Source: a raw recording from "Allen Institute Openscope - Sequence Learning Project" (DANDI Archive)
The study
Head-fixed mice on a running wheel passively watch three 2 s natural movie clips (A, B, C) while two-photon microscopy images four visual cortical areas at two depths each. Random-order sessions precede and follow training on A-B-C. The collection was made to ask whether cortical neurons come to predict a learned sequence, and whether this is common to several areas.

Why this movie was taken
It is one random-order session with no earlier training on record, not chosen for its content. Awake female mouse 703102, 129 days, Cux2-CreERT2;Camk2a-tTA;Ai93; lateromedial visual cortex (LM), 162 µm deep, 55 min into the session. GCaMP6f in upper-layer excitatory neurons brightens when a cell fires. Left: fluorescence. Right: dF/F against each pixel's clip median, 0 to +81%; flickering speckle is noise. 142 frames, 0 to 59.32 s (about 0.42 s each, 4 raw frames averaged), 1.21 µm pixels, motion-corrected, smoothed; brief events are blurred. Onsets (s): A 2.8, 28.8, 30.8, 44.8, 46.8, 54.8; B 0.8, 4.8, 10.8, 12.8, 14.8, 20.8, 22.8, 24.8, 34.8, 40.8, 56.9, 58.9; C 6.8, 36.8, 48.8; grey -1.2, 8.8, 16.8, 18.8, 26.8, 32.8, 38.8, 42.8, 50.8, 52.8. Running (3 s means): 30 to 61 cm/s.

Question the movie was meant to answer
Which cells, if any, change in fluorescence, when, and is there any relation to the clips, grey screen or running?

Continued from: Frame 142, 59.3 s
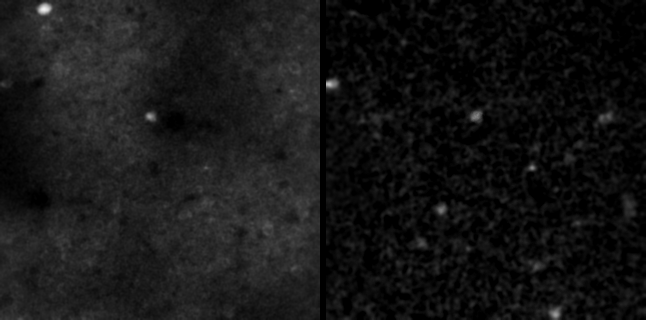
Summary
In LM, visual input, arriving largely through V1, combines with recurrent and state-related signals, and spiking lets in calcium that GCaMP6f reports. Most upper-layer cells stayed quiet, and a few fired at a time, in changing groups.

During A, a triangular neuron fired on all six presentations, strongest 0.7 to 1.2 s after onset (3.8, 29.9, 31.6, 45.9, 47.5, 56.0 s), and another soma fired within 0.3 s on all six. During C, one soma fired 0.4 to 0.6 s and another 1.1 to 1.3 s after onset on all three. During B, a lower-edge soma fired within about 0.9 s on 10 of 12 presentations. A late-B neuron fired strongly about 2 s after the first three distinct B runs began to repeat (2.9, 6.7, 13.0 s), then only weakly or not at all.

Two neurons behaved differently. The very bright soma burst under grey (from 9.3, 18.1, 33.2, 40.0, 43.3 and 51.3 s). The neuron beside the probable vessel burst mostly under grey (20.6, 28.6, 40.4, 43.8, 53.0 s), but once during B (24.4 s), filling its dendrites, which cleared before its soma.

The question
The movie answers this largely. Several cells clearly change, and A and C each have neurons that kept one phase on every presentation, whatever came before. The lower-edge soma is the best B link, but it also fired early in one A and one C, so it may partly follow scene cuts. Five days later, in the same field, the triangular A, late-C and late-B cells fired at these phases on every presentation examined, which supports stable visual drive. Diffuse brightening after clip onsets was nearly as large over vessel shadows as over tissue, so it is not counted as firing.

For grey, every clear rise of the very bright soma began there. In raw fluorescence it rose in nine of ten greys, weakly in some, and no clip brought a comparable rise. Running never stopped, so its effect is untestable here, and nothing shows sequence prediction.

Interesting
1. Two neurons favour grey while the mouse runs, and the very bright one starts first or together with the other. They may be released from visually driven inhibition, or signal missing visual flow during running, as proposed for mismatch neurons elsewhere. I am fairly sure of the very bright soma's preference, but not of its cause; heavy indicator expression could alter its firing. Epileptiform events were reported in one of seven mice of this genotype (PMC5604087), but those were population-wide, unlike these single-cell bursts. Test: compare grey at rest and while running, vary grey length, and couple visual flow to running.

2. Dendrites repeatedly clear before the soma (21.0 to 21.5, 40.8 to 41.2, 54.3 to 54.7 s). Surface-to-volume ratio probably explains this, though dim branches cross detection sooner. I am confident of the order, not the mechanism. Test: fast imaging of soma and branches, fitting decay times after counted spikes.

3. Reliability differs between cells: the triangular A neuron never failed, while late-B and mid-B cells fired strongly in the first three B clips that followed other stimuli, then lapsed. Adaptation, state or eye position could gate them. I am moderately sure, with one session of repeats. Test: many repeats with eye tracking and controlled preceding clips.

